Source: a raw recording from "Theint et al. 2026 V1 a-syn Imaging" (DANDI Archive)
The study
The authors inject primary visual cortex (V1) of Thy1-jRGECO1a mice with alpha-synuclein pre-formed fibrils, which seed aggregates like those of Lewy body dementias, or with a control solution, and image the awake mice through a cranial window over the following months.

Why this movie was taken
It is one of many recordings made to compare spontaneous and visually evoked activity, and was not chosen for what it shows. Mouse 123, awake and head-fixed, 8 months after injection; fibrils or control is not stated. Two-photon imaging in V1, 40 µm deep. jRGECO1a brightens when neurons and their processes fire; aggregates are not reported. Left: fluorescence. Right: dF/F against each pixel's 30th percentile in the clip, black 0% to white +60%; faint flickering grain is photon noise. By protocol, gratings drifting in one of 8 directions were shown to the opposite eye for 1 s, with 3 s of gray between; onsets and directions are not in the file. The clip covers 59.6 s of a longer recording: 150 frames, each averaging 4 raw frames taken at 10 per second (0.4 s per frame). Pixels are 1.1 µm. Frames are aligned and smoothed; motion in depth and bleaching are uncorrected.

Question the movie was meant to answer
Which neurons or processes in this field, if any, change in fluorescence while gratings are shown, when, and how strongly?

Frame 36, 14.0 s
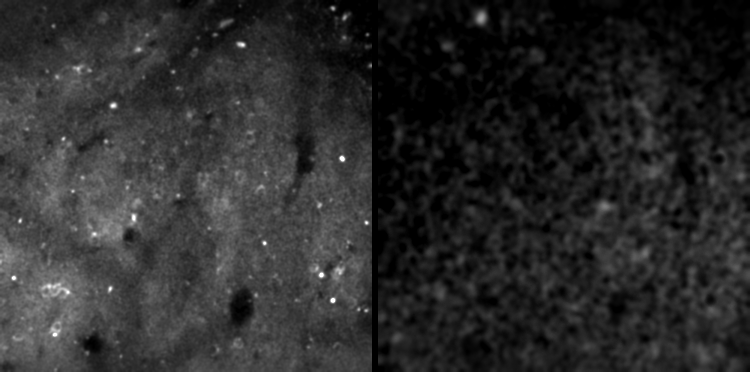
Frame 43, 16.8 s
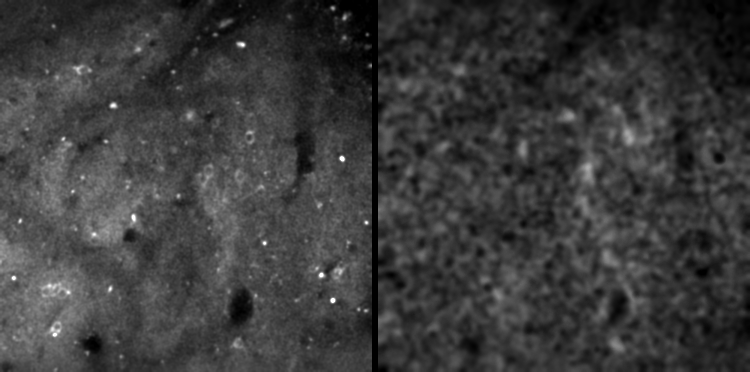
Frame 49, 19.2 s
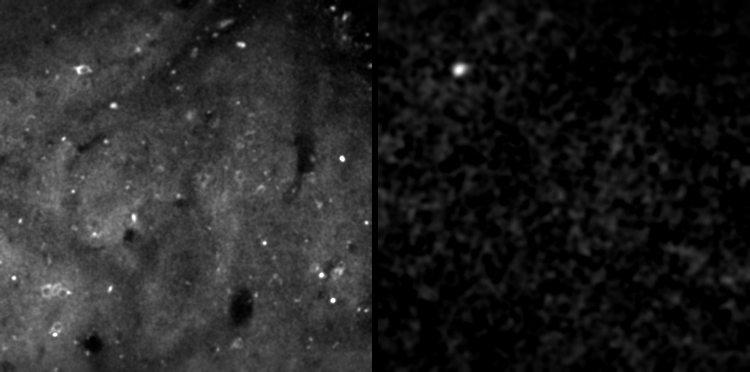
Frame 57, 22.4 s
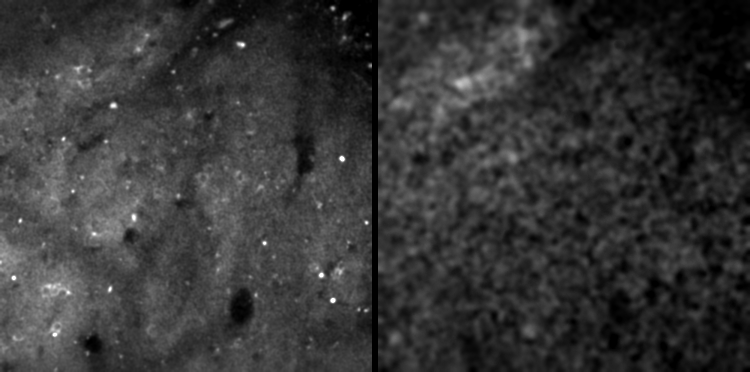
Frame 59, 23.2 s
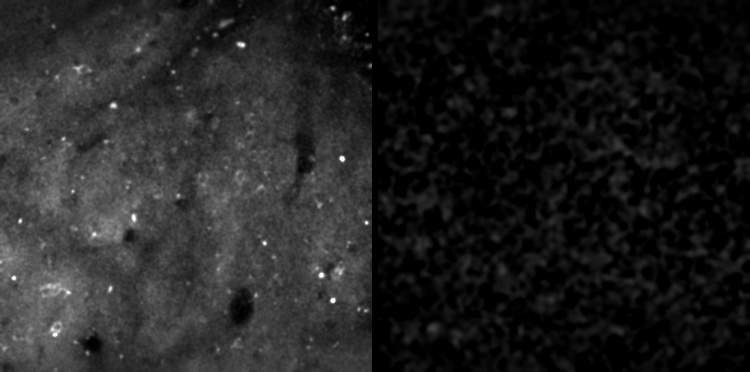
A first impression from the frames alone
The same small group of cells or processes seems to light up together at 11.6, 23.6 and 39.6 s. Seen: at 11.6 and 23.6 s the central ring-shaped cell, a spot above it, a weak patch on the far side and the lowest ring-shaped cell stand out together over a weak background, at matching positions. At 39.6 s the central ring, far-side patch and lowest ring return, and the upper spot is faint. The three moments are 12 and 16 s apart, so they share one phase (3.6 s) of the 4 s cycle, about 2.5 s after the averaged neuropil peak. Known: V1 neurons form ensembles that recur both spontaneously and under visual drive. Inference: this may be a recurring ensemble, active late in the gray period or tied to one direction with a long delay. The notes followed these cells singly and did not report the repeated set. Three repeats picked by eye are weak evidence, and at 50.8 s the ring flares without most of its partners.

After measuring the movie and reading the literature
Three shared flashes, but no proven cell group
Four spots in mouse visual cortex really do brighten together at three moments in one minute, but the cell that ties them together flares at least four other times without the full set, and overlaps this good are not clearly rarer than chance once the search for them is counted.

The question is whether four spots in superficial visual cortex form a group that fires together, or only happened to be bright together at 11.6, 23.6 and 39.6 s.

The brightening is real. In the right panel the only frames, of 150, in which all four spots are in the top 15% of their own values are 30, 60, 99 and 100. In the left panel, with surrounding neuropil removed, the central cell and far patch are clear at all three moments, the upper spot at two, and the lowest ring weak at each.

The tests that a group needs mostly came out against one, and one test cannot be run: stimulus times are missing. The full set accompanies 3 of the central cell's 7 peaks. Away from the three chosen moments the central cell is not positively correlated with any partner (-0.03, 0.05, -0.26), and at its four other peaks the partners are no brighter than chance (p 0.87, 0.29, 0.81). Taking the three frames as given, the overlap looks rare: three partners where 0.31 are expected, p 0.004. But those frames were chosen because of the overlap. Allowing for the choice, the best overlap in the field is 4 sites against 2.75 in independently shifted data (p 0.07), or 3.4 when the central cell is shifted against the intact field (p 0.44).

Some results lean the other way. A looser cut gives 8 sites against 4.25 (p < 1/300), though 5.79 (p 0.10) against the intact field. A seeded test at a lower threshold gives p 0.037. The far patch and lowest ring stay weakly correlated outside the three moments (0.21, p 0.008). The tests detect three strong implanted partners in 92% of trials but two in only 50%, and the real partners are weaker. A weak group is not excluded.

I therefore favor (about 70%) a frequently active cell in a field with shared fluctuation, from which a coincident set was noticed. That such shared activity exists is measured: distant sites share more active frames than shifted data here and in 3 of 5 other movies, one with a black screen. Its source, stimulus or brain state, is untested. Timing does not settle it: seven peaks do not lock significantly to 4 s (p 0.12).

The one overlapping movie leaves all four sites out of view. Averaging to 0.4 s can create apparent synchrony, and one minute supplies three moments only. Recurring V1 ensembles are established with longer data and shuffled controls (PMC8376248); this adds nothing new to them. The source preprint could not be opened.

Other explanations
(1) A weak or rarely active ensemble of these cells. For: p 0.004 at the chosen frames, the 30/60 match, and the F-L held-out correlation. Against: C's held-out correlations near zero or negative, full set at 3 of 7 C peaks, search-corrected p 0.07-0.44 at top 15%. About 15%.
(2) Direction-tuned late or offset responses to gratings. For: chosen frames share one phase. Against: seven C peaks have phases 2.8, 0, 0, 0.8, 3.6, 0, 2.8 s (R 0.55, p 0.12), too few peaks to exclude locking. Neuropil power is larger at 2.0 than at 4.0 s (0.146 vs 0.026), so the phase reference is unsure. Cannot be run without the stimulus log. About 10%.
(3) Shared neuropil or depth motion. For: raw correlations among the four are 0.40-0.61, falling to -0.05 to 0.30 after subtraction. Against: sharp spots survive subtraction in both panels. Depth motion is uncorrected and untested. About 5% as the sole cause.

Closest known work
PMC8376248 (opened, passages), nearest: ensembles in awake mouse V1 layer 2/3, spontaneous and during gratings, defined by significant coactivity and frame similarity, checked by shuffling. Same: area, awake state, logic. Differs: L2/3 with 81 ms bins and 5-min sessions; here 40 um deep, 0.4 s bins, one minute, and no firm excess over chance. Left as new: nothing.
PMC5519560 (opened, passages): V1 neuropil is spatially coherent and contamination inflates cell-to-cell correlations (about 0.05 after correction). Same effect on raw traces here. Differs: L2/3, other indicators.
PMC8643497 (opened, passages): fibril-seeded mice, S1 L2/3; pairwise correlations unchanged when stationary, raised during whisking. Differs: area, seeding site; treatment unknown here.
PMC9197391 (not opened; abstract): mechanisms of ensemble formation in V1 slices.

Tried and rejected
My first draft said L does not brighten at the three moments and called the sighting only partly confirmed. The right panel shows it does; corrected.
Shift test on the four chosen sites: p 0.0004 for mean correlation; F at all seven C peaks p < 0.001. Both use the frames that chose the sites.
The 41-site test in a check (17 site pairs coinciding three times or more, null 13.8) did not include U among its active sites at frame 30 or 60, so it is weak evidence on this group; replaced by tests with all four sites forced in.
Whole-field frame similarity: best triple 0.27 vs null median 0.24, 95% 0.28; 60 vs 100 without C r 0.02. Other C-joining sites at 3 of 7 peaks: (207,72), (223,197), (363,175), so U and F are not special in this.
Excerpting and averaging: the clip is 600 of 1,500 raw frames, 4 averaged. Averaging to 0.4 s can merge events up to 0.4 s apart into apparent synchrony, and a one-minute excerpt gives only three moments. Percentile baseline, smoothing and 0-60% clipping affect the right panel, but the joint rise is also in the left panel at the weaker top-20% cut. A single plane cannot show whether a patch is a soma or a process. Order within 0.4 s is untested.

